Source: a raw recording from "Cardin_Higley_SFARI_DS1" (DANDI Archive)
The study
MeCP2 regulates gene expression; its loss causes Rett syndrome and its excess causes MECP2 duplication syndrome. The authors imaged neocortical activity in awake, head-fixed control, MeCP2 knock-down and MeCP2 overexpression mice.

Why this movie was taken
It is one of many recordings collected to compare large-scale activity between groups, and was not chosen for its content. Male mouse 404, CRISPR MeCP2 overexpression. The dorsal neocortex, both hemispheres, is seen from above; the picture may be rotated or mirrored. GCaMP brightens with pooled neural activity; each pixel pools many cells. The authors corrected for blood flow, but changes along the midline and rear veins are likely residual blood signal; mottling is noise. Left: fluorescence, fixed contrast. Right: dF/F against each pixel's clip mean, smoothed, black -3.3%, white +5.0%; mid-dark grey is no change. 200 frames, 0.3 s apart (three 10 Hz frames averaged), 0 to 59.7 s. No scale, no listed stimulus. Wheel speed (2 s means): 15 cm/s in the first 2 s, 0 until about 26 s, then 17 to 37 cm/s to the end; face movement was also recorded. Motion and bleaching were not corrected for this clip.

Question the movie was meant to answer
Does cortical fluorescence change over the minute, where and when, and does any change relate to running or face movement?

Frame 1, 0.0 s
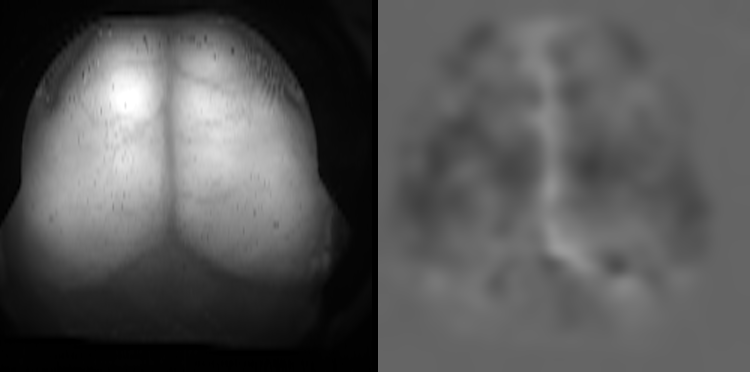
The dorsal neocortex of an awake mouse lies exposed to view, its two hemispheres meeting at the midline and diverging at the rear, where dimmer tissue, probably midbrain or cerebellum, lies behind them. Frontal motor areas should occupy the narrow end, somatosensory cortex the middle and flanks, and visual and retrosplenial cortex the rear. When neurons fire, calcium enters and GCaMP brightens, so each pixel pools many cell bodies and their surrounding neuropil. In other work, running and facial movement accompany arousal, with cholinergic and noradrenergic input that shifts activity across much of the cortex. MeCP2 overexpression could alter this coupling by changing gene expression in neurons, but one animal cannot show that. The recording asks whether cortical activity follows the animal's shift from rest to running.

The mouse is on the move now (15 cm/s), yet the cortex is not broadly active: most of it sits near or slightly below its clip mean, lowest in roughly paired patches beside the midline and along both flanks. The bright frontal patch in one hemisphere's raw fluorescence has no matching dF/F rise, so it probably reflects uneven expression or illumination. The raised midline and rear vein most likely carry residual blood signal.

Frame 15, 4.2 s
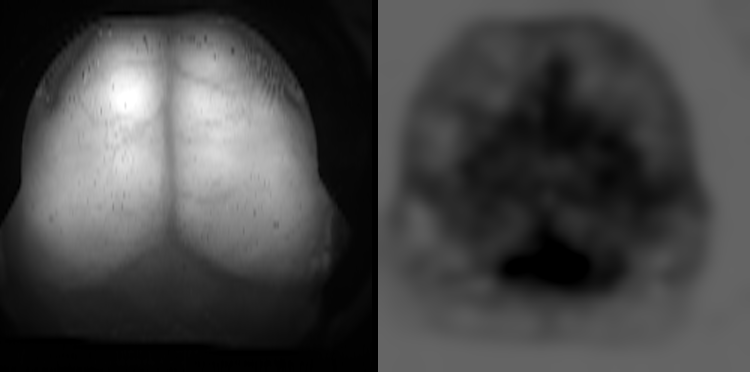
Cortical activity probably falls as the mouse stops running. After a slight, widespread lift at 0.6 s, both hemispheres return near their clip mean by 1.5 s. The medial and central cortex then drops, first as paired patches at 2.7 s, probably in somatosensory and adjoining motor areas and deeper in one hemisphere. By 4.2 s the low signal covers most of the central cortex on both sides, while parts of the flanks and the rear-lateral cortex, probably visual, stay closer to their mean. Bilateral spread over seconds fits withdrawal of shared arousal drive, with less firing and calcium being cleared from neurons.

Blood offers a rival explanation: vessels commonly dilate a second or two after activity, and extra haemoglobin absorbs light. The deepest drop lies at the rear junction of the hemispheres, over the venous confluence, and the midline has reversed from raised to low, so residual blood signal probably contributes there and perhaps to the surrounding cortex. One stop cannot separate the two.

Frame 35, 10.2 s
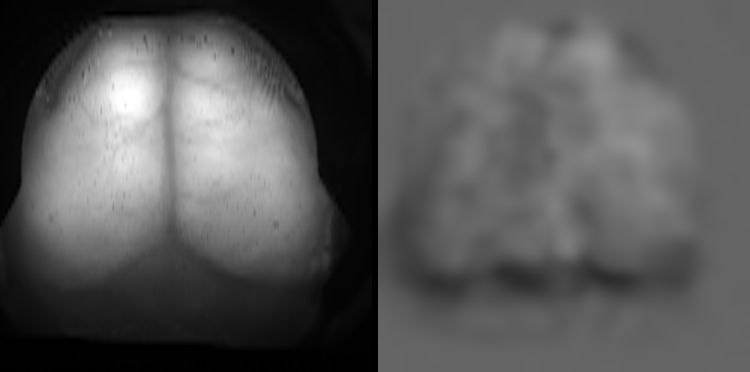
The cortex keeps fluctuating while the mouse sits still, so these changes do not need running. The low of 4.2 s first deepens, to about 2.4% below the clip mean at 4.5 to 4.8 s; most areas then regain nearly two points within 0.3 s. After a shallower dip near 6 s, the cortex sinks to a second, slightly deeper low at 7.8 s. I therefore correct my last note: because a similar drop recurs with the wheel at rest, stopping need not have caused the first.

Pooled firing probably rises and falls together across areas, as in quiet wakefulness in other mice, through shared thalamic and neuromodulatory input and callosal connections. The second low again falls hardest on medial-central cortex on both sides. At 9.3 s only paired frontal and lateral patches rise above their mean, while central cortex is at its mean and posterior cortex below; after a brief dip at 9.9 s, a slight, more diffuse rise follows at 10.2 s. The face score doubles from 12 at 6 to 8 s to 24 at 8 to 10 s, so whisking or another facial movement may have brought the patches up. In other mice, cholinergic and noradrenergic axons in cortex become active with facial movement even without walking (PMC10238096). Two-second means cannot show which came first.

At 9.3 s the venous confluence is deeply low while those patches are raised, so the venous signal alone cannot explain them. At 5.1 s, however, confluence and cortex brighten together, so blood or movement may share in that jump.

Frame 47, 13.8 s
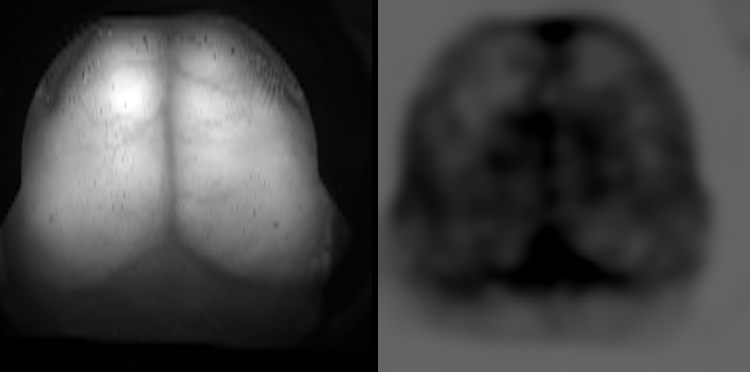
The cortex goes through its first broad rise at rest, then falls almost as low as before, all with the wheel still. Both hemispheres climb to a peak about 1% above their mean at 11.4 to 11.7 s, strongest in paired frontal, probably motor, areas and along the lateral cortex of one side. They return near the mean by 12.6 s and slip below it at 13.2 s, when small paired patches in frontal cortex stay slightly raised.

The rise and decline fit a shared bout of firing followed by calcium clearance. The face score is 28 at 10 to 12 s, its highest since the mouse stopped, and falls to 14 in the next two seconds, so a facial movement with arousal may accompany the bout. The fall by 13.8 s is steep: within 0.6 s nearly the whole cortex darkens to about 2.2% below its mean, slightly less than in the lows at 4.8 and 7.8 s. Medial-central cortex is again among the lowest, so this looks like the same kind of event, perhaps a synchronous pause in firing. The midline, frontal pole, rear veins and cortical margins darken with it, as they did in those earlier lows, so blood volume or brain movement may deepen it. Unlike at 11.4 s, vein and cortex are now low together.

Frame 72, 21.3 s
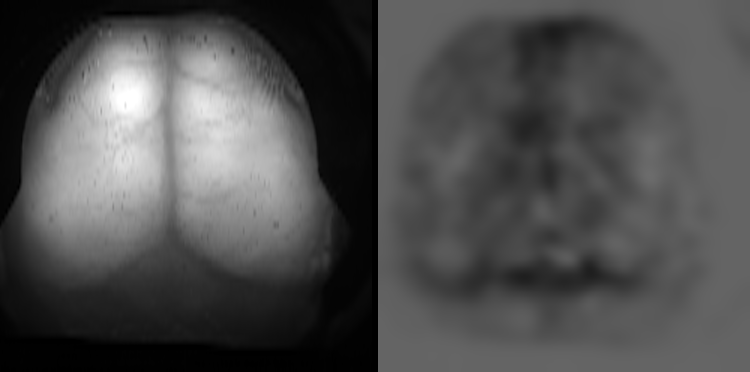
The cortex climbs out of its low and settles into a quieter stretch, with the wheel still at rest. The recovery is uneven: by 15.0 s the flanks, and especially the lateral cortex of one hemisphere, are lifting while medial-central and medial frontal cortex stay about 2% below their mean. By 16.8 s most areas are within about 1% of it. Medial-central cortex sinks again, more mildly, at 17.7 to 18.0 s, and medial frontal cortex from 18.9 to 20.4 s, while lateral and posterior areas hold closer to the mean during the second of these dips. Cortex as a whole stays below its clip mean throughout, with no broad rise like that at 11.7 s.

Pooled firing is probably low and less synchronous, as expected without a strong arousal bout; the face score is also low, 9 to 13. Since the clip mean includes later running, a resting cortex would sit below it if running raises activity. The recurring medial dip could be local neural, but its overlap with the midline vessels leaves blood possible. The rear veins stay low even as cortex recovers, which suggests that the large veins hold more blood while the mouse rests.

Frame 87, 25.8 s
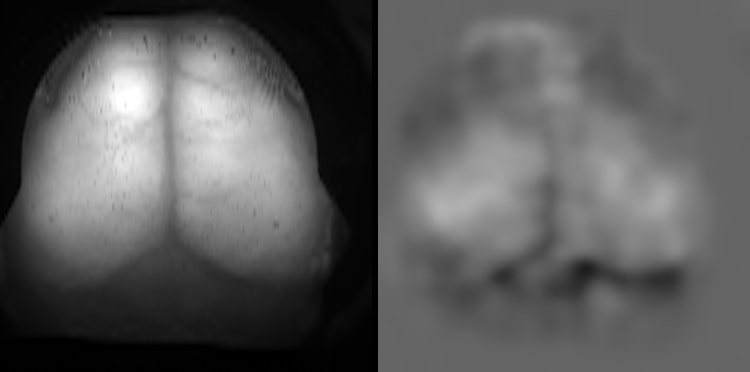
The cortex switches from a quiet state to a broad, bilateral rise just before running begins. Through 24.9 s most areas sit slightly below their mean with only small, changing patches. They near it at 25.2 s and pass it by 25.5 s, and by 25.8 s central, lateral and posterior cortex have brightened by 1 to 1.6% on both sides, strongest in paired lateral patches, probably posterior somatosensory and neighbouring visual cortex. Frontolateral areas stay near or below their mean, so this differs from the frontally weighted rises at 9.3 and 11.4 s.

Many neurons probably fire together as arousal-related input reaches these areas. Mean wheel speed is still zero for 24 to 26 s, so the start of the rise precedes sustained running, although a posture shift, a slight wheel movement at the end of that window or whisking could accompany it. In other mice, cortical activity ramps up before spontaneous locomotion (PMC10120783), and whisker movement and neuromodulatory axon activity also begin before walking (PMC10238096). The face score for the same 2 s is only slightly raised, at 17.

A 0.6 s rise is fast for vessel dilation, which would usually darken tissue. The rear veins remain dark as they have been since the mouse stopped, so that darkness is not a new sign of movement.

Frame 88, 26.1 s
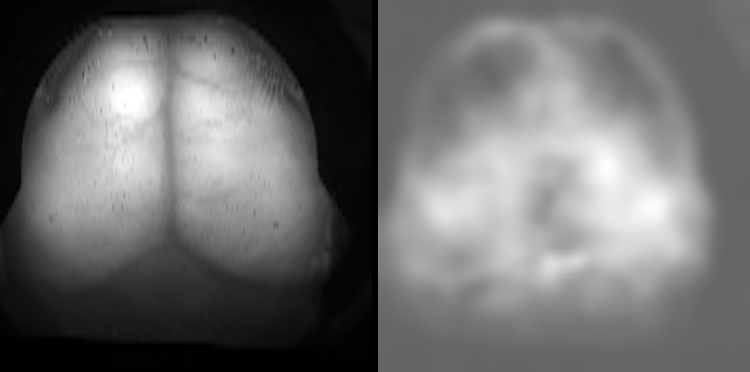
The cortical rise accelerates into the strongest, widest activation so far as running begins. Within 0.3 s the cortical average climbs from 1 to nearly 3% above its mean, with central, lateral and posterior cortex brightening on both sides. The paired posterior-lateral patches intensify, and a more medial patch, perhaps limb somatosensory cortex, becomes prominent in one hemisphere. Frontolateral areas stay near their mean, and posterior midline cortex, probably retrosplenial, rises less than its surroundings.

Because the pattern from 25.8 s grows in place, increased pooled firing is a good explanation for much of it, with calcium accumulating as limb feedback and arousal input reach these areas. The face score also jumps, from 17 to 44 between the 2 s windows on either side of 26 s, so facial movement and running begin too close together to separate.

Not all of the rise need be neural. The rear venous confluence, low throughout rest, turns high. In other mice, locomotion constricts dural vessels (PMC4181491) and lowers haemoglobin in the large midline veins (PMC11931294), which would brighten the tissue beneath. Even a calcium-insensitive fluorophore brightens by about 1% at locomotion onset under two-photon imaging, largely from vessels (PMC12119086). Brain movement may add to the change, but blood leaving these veins fits a shift tied to running.

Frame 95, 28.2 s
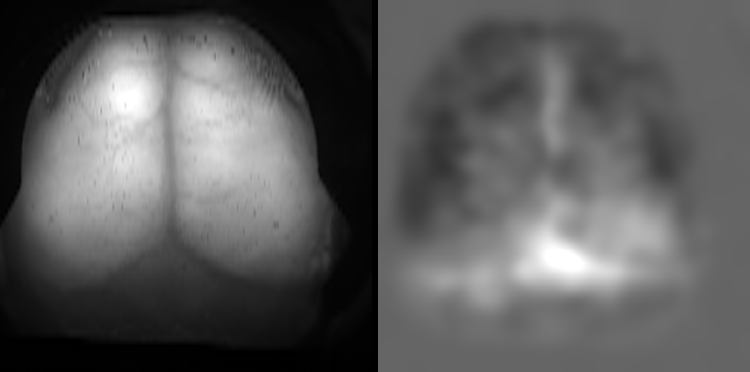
The cortex peaks early in running, then loses most of its activation while the wheel speeds up, so this response looks like an onset transient rather than a steady signal of speed. Central, lateral and posterior areas peak at 26.4 s, more strongly in one hemisphere, ease by 27.0 s, and surge briefly again at 27.3 s. In that second surge a posterior-lateral patch, probably visual or neighbouring cortex, stands out in the stronger hemisphere and lasts through 27.6 s. Over the next 0.6 s frontal and lateral cortex fall below their mean on both sides, while posterior cortex of the same hemisphere stays moderately raised. Mean wheel speed meanwhile goes from 19 cm/s at 26 to 28 s to 37 cm/s in the next 2 s.

Pooled firing probably surges at the start of movement, then adapts or is restrained by inhibition as calcium clears. In other mice, widespread activation at locomotion onset also diminishes in steady walking, and cortical activation falls with increasing speed (PMC10120783). Running sustains visual cortical activity in other mice, which could explain the posterior remainder.

Dilation of vessels within cortex could deepen the frontal and lateral fall, and brain movement could add to it. The midline and venous confluence stay high as cortex dims, probably because these large veins hold less blood during running and the correction is imperfect, so signal beside them is hard to interpret.

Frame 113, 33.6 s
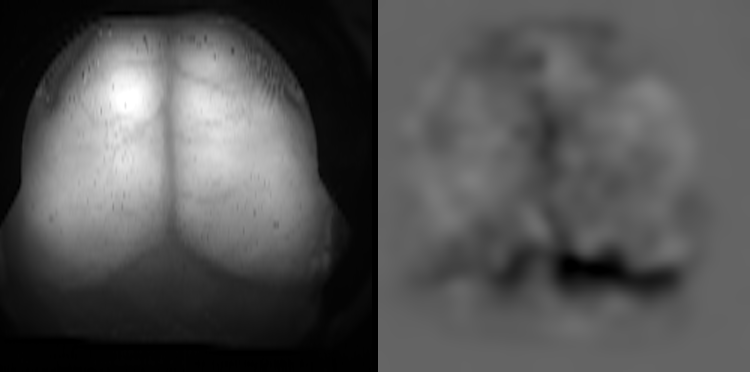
The cortex shows a second broad rise and fall while the mouse keeps running. The posterior patch in one hemisphere has largely faded by 29.1 s, so that patch no longer supports sustained visual activation. From 29.4 s both hemispheres lift, with a first crest at 30.6 s, a brief easing, and a higher one at 31.8 s, when central, posterior and lateral areas are 2 to 2.5% above their mean while medial frontal patches lag. By 32.7 s the cortex is near its mean, with frontal areas below it, so the onset surge was not the only activation, as "onset transient" implied.

Fluctuating arousal, limb feedback or facial movement could drive this synchronous bout of firing. The cortical margins and tissue behind the cortex also rise at 31.8 s, but light scattered from active cortex could do this: fluorescence from deep cortex can spread over several millimetres at the surface (PMC7647397). The raised midline and rear veins more probably reflect residual blood signal.

Between 32.7 and 33.6 s the venous confluence falls from high to very low, and the midline darkens, yet most cortex stays near its mean and its lateral parts lift slightly. The venous swing therefore probably does not report a cortex-wide loss of firing.

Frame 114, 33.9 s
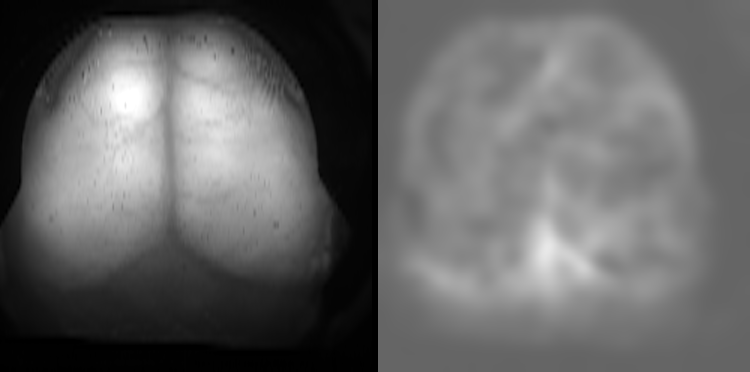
The cortex lifts broadly in a single step as the mouse runs, and shared firing, blood and brain movement could all contribute. Within 0.3 s both hemispheres go from near their mean to about 1.2% above it, frontal areas included, but no paired somatosensory or visual patches emerge as they did from 25.8 s. The rise is about as large as the resting one at 11.7 s, so a synchronous increase in firing under arousal input is plausible, and its even spread would suit a widely projecting source.

The strongest change, however, is in the venous confluence and the vein bordering the rear of one hemisphere, which flip from very low to high. The midline, the cortical margins and the tissue behind the cortex also rise. Slow vessel dilation cannot easily produce so quick a reversal. In other mice, locomotion constricts dural vessels (PMC4181491), lowers haemoglobin early in the large midline veins (PMC11931294), and can move the brain relative to the skull (PMC12119086), so a stride or change of posture may act on the veins here, though the frames do not show the body. A lift that coincides with such a jump in the veins is weak evidence for renewed arousal on its own.

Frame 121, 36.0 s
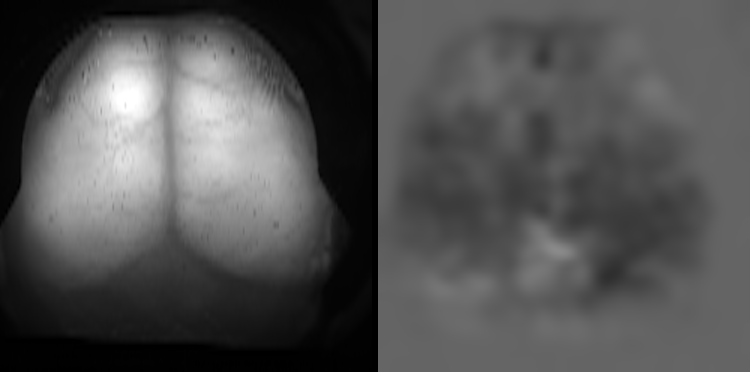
The cortex holds its modest lift for about 1.5 s, then drops broadly although the mouse is still running, so running does not keep it above its clip mean. Both hemispheres stay about 1% raised through 35.4 s while the venous signal changes shape, which favours a shared neural contribution to the lift of 33.9 s.

By 35.7 s most areas are at their mean, and by 36.0 s central, lateral and posterior cortex, probably somatosensory and visual, fall below it on both sides while frontolateral areas stay nearer it. These are broadly the territories that rose at running onset. Pooled firing there may fall as arousal or limb input wanes or inhibition grows, letting calcium clear.

Delayed vessel dilation could deepen the drop, but its speed suggests it is not the sole cause. From 34.8 to 35.4 s, posterior midline cortex darkens beside a raised venous confluence, an adjacent dark–bright pair suggesting brain displacement or vessel change. At 36.0 s the confluence remains raised, so it does not mirror the cortical fall.

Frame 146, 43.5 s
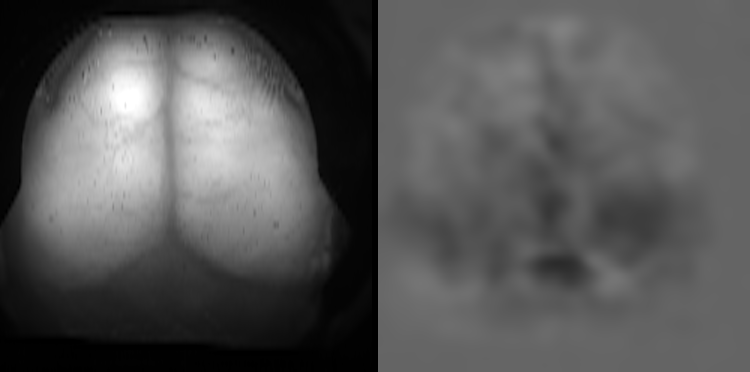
The cortex recovers from its broad low, which first deepens to about 1.2% below the mean at 36.3 s, but firing probably becomes unevenly distributed during continued running. Most areas are back near their mean by 37.2 s. A modest rise then appears in medial frontal-central cortex, probably motor and adjoining limb somatosensory areas: it spans both hemispheres at 38.4 s, spreads more widely and peaks at 39.3 s, and gives way to a mild general dip by 40.2 s. It is much weaker than the running-onset surge, which fits motor and limb-feedback activity without another large arousal bout.

Posterior-lateral cortex, probably visual, behaves differently. It is below its mean in one hemisphere through much of the recovery, is low on both sides at 40.2 s, and nearly evens out at 41.1 s. It sinks again on both sides by 42.0 to 42.3 s, recovers briefly, and is low once more at 43.5 s, deeper in that hemisphere, while frontal cortex stays slightly raised. Reduced local drive or inhibition could explain this, as could local vessel dilation; either way, sustained running does not hold this region high.

The midline shifts from raised at 41.1 s to low at 43.5 s, when the venous confluence is also dark, so medial changes remain open to blood or movement effects.

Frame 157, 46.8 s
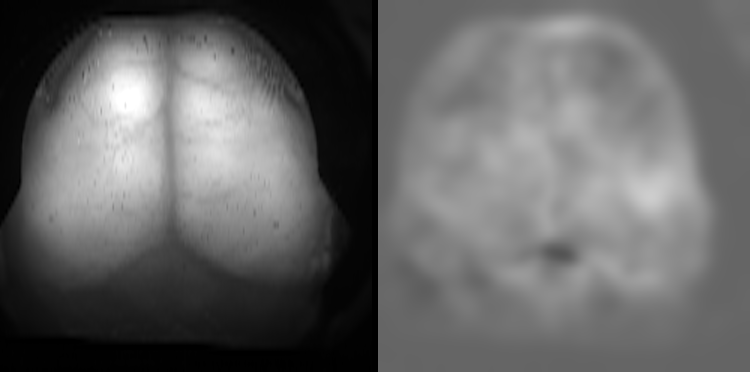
The cortex produces two bouts of activation within about 3 s of continued running, so its pooled firing still comes in bursts rather than holding at a level set by running. Posterior-lateral cortex recovers from its low by 44.7 s as one hemisphere's central cortex, probably limb somatosensory, brightens; by 45.0 s this spreads across that hemisphere and more weakly into the other. By 45.6 s the rise has collapsed, leaving a medial-central low in the opposite hemisphere. From 46.2 to 46.8 s both hemispheres rise again, with a lateral patch strongest in the first hemisphere, partly overlapping the area that was low at 43.5 s, while frontolateral areas lag.

That regional reversal favours changing local drive, perhaps limb or whisker feedback on top of shared arousal, over a lasting suppression. The venous confluence stays dark through both the 45.0 s rise and the 45.6 s fall, so it does not simply mirror the cortex. The bright margins and frontal rim at 46.8 s may be light scattered from active cortex or a sign of brain movement; they do not decide how much of the second rise is neural.

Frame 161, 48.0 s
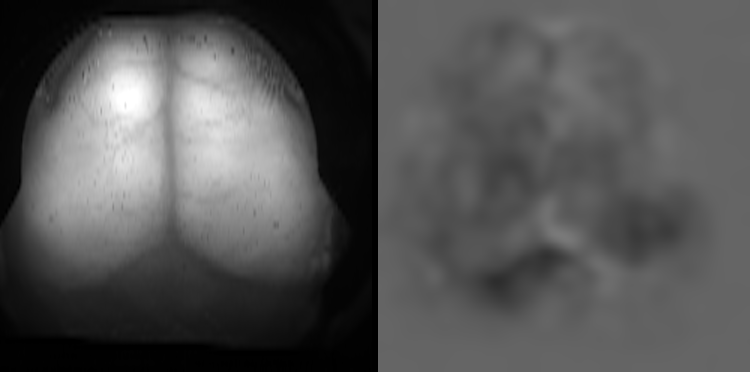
The cortex ends its second burst over about 1.2 s while the mouse keeps running, and the two hemispheres quieten at different times. Frontal and lateral cortex of one hemisphere falls to its mean or slightly below by 47.4 s. The other keeps a medial frontal-central patch, probably motor or limb somatosensory, and the lateral patch from 46.8 s raised, both weakening through 47.7 s. By 48.0 s medial-central cortex is low on both sides, as in the resting dips, so this low recurs across behavioural states.

Shared drive probably fades first, leaving local limb or whisker input to sustain firing in those patches until calcium clears. The second hemisphere's posterior-lateral cortex, probably visual, then sinks again near its 43.5 s low, just behind the earlier lateral patch; renewed inhibition or delayed vessel dilation could explain this.

The venous confluence alternates dark and bright between samples, and by 48.0 s bright and dark bands lie side by side there, favouring brain movement over firing at the rear midline.

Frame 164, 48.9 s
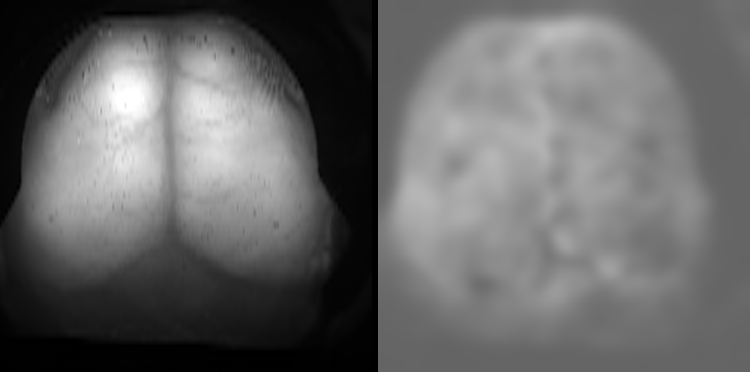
The cortex swings from its widespread low to a broad rise in under a second of continued running, probably through renewed shared firing with some blood or movement added. By 48.3 s the hemisphere that had quietened first is back near its mean, while the other keeps its medial-central and posterior-lateral lows. Both lift sharply by 48.6 s, and by 48.9 s the rise is nearly uniform, about 1.7% above the mean, without the paired patches of running onset. Shared arousal input could recruit many areas together.

The lateral and rear margins of the first hemisphere lead at 48.6 s, tissue behind the cortex also lifts, and the venous confluence goes from very dark at 48.3 s to mixed. A venous pressure change or brain movement could therefore contribute, although light scattered from active cortex may also reach the margins, so its share is unknown.

The posterior-lateral region of the second hemisphere, probably visual, lags and remains slightly weaker than its surroundings at 48.9 s. Its local deficit may thus persist beneath the shared lift, through weaker drive or slow vessel dilation.

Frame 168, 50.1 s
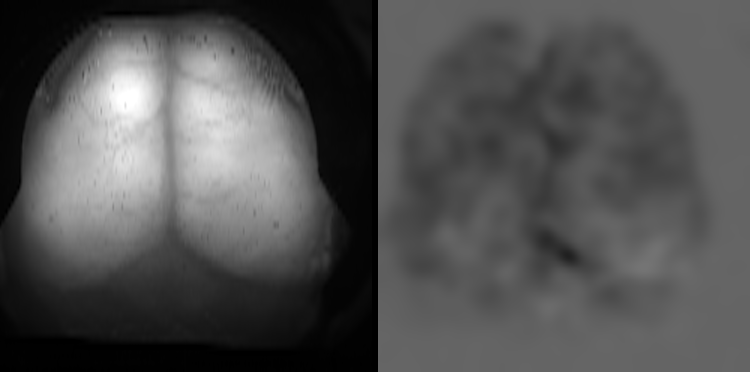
The cortex loses its broad activation from front to back over about a second, though the mouse keeps running. The nearly uniform lift eases by 49.2 s, then medial-central and posterior cortex, probably limb somatosensory and visual, brighten on both sides at 49.5 s as frontal areas weaken. By 49.8 s frontal and lateral cortex are slightly below their mean while posterior cortex stays raised, and by 50.1 s nearly everything is low. This resembles the sequence after running onset: shared drive may fade first, with visual areas firing slightly longer before calcium clears.

The posterior-lateral region that lagged at 48.9 s is raised by 49.5 s and remains the least depressed area at 50.1 s, so its deficit did not persist as I suggested, and slow vessel dilation explains it less well.

At 49.5 and 49.8 s, however, the rear venous region is brighter than the cortex, crossed by only a small dark streak, and tissue behind the cortex brightens with it, so venous change or brain movement may exaggerate the posterior rise. The final drop, within 0.3 s and including the midline, may be partly movement too.

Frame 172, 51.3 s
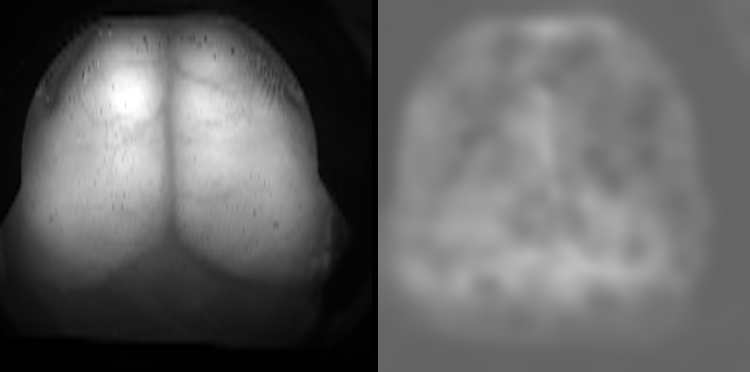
The cortex recovers from its low into another broad activation within about a second, with the mouse still running. After bottoming near 50.4 s, one hemisphere's lateral and central cortex lifts first, by 50.7 s, while posterior cortex on both sides stays low. That includes the posterior-lateral region that had held up longest, so its relative sparing at 50.1 s was brief. By 51.3 s posterior cortex, probably visual and adjoining somatosensory, is the most raised on both sides, while medial frontal and some central patches lag.

Broad rises have now come roughly every 2 s since 45.0 s. This probably reflects waxing and waning shared arousal or movement-related input, since spontaneous vessel oscillations in other mice are usually slower, near 0.1 Hz.

Blood and movement remain rivals. The venous confluence goes from very dark at 50.4 s to raised at 51.3 s, right beside the posterior maximum, which may therefore be exaggerated. The frontal rim, margins and tissue behind the cortex brighten too, but scattered cortical light could explain that.

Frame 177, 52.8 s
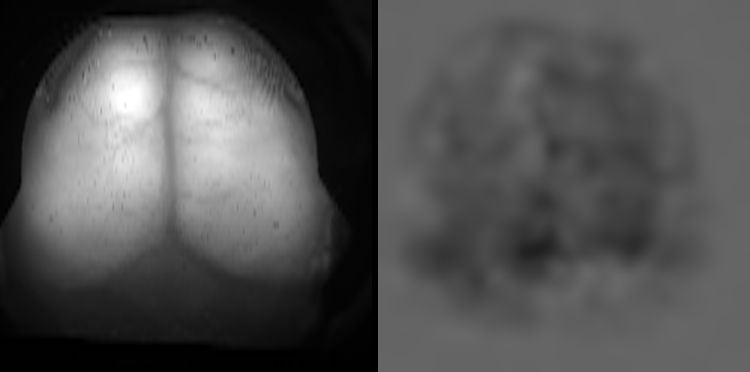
The cortex holds its broad activation for almost a second, then loses it within about 0.6 s as the mouse keeps running. Both hemispheres remain raised through 52.2 s, with paired patches at the posterior-lateral margins, perhaps auditory or lateral visual cortex, strongest at 51.9 s. Most areas are near or below their mean by 52.5 s and clearly low by 52.8 s. Shared arousal or movement-related drive may hold pooled firing up and then withdraw, letting calcium clear.

Unlike at 50.1 s, posterior cortex, probably visual, is not spared: it keeps slightly raised strips at 52.5 s but holds some of the deepest lows by 52.8 s. Front-to-back decline is therefore not a fixed ending to each burst.

The venous confluence turns sharply dark at 51.6 s while cortex stays raised, and mostly recovers within 0.3 s, which fits brain movement better than firing or slow dilation. Because the patches hug the margins and the confluence is dark again at 52.8 s, movement or blood may exaggerate both the rise and the fall.

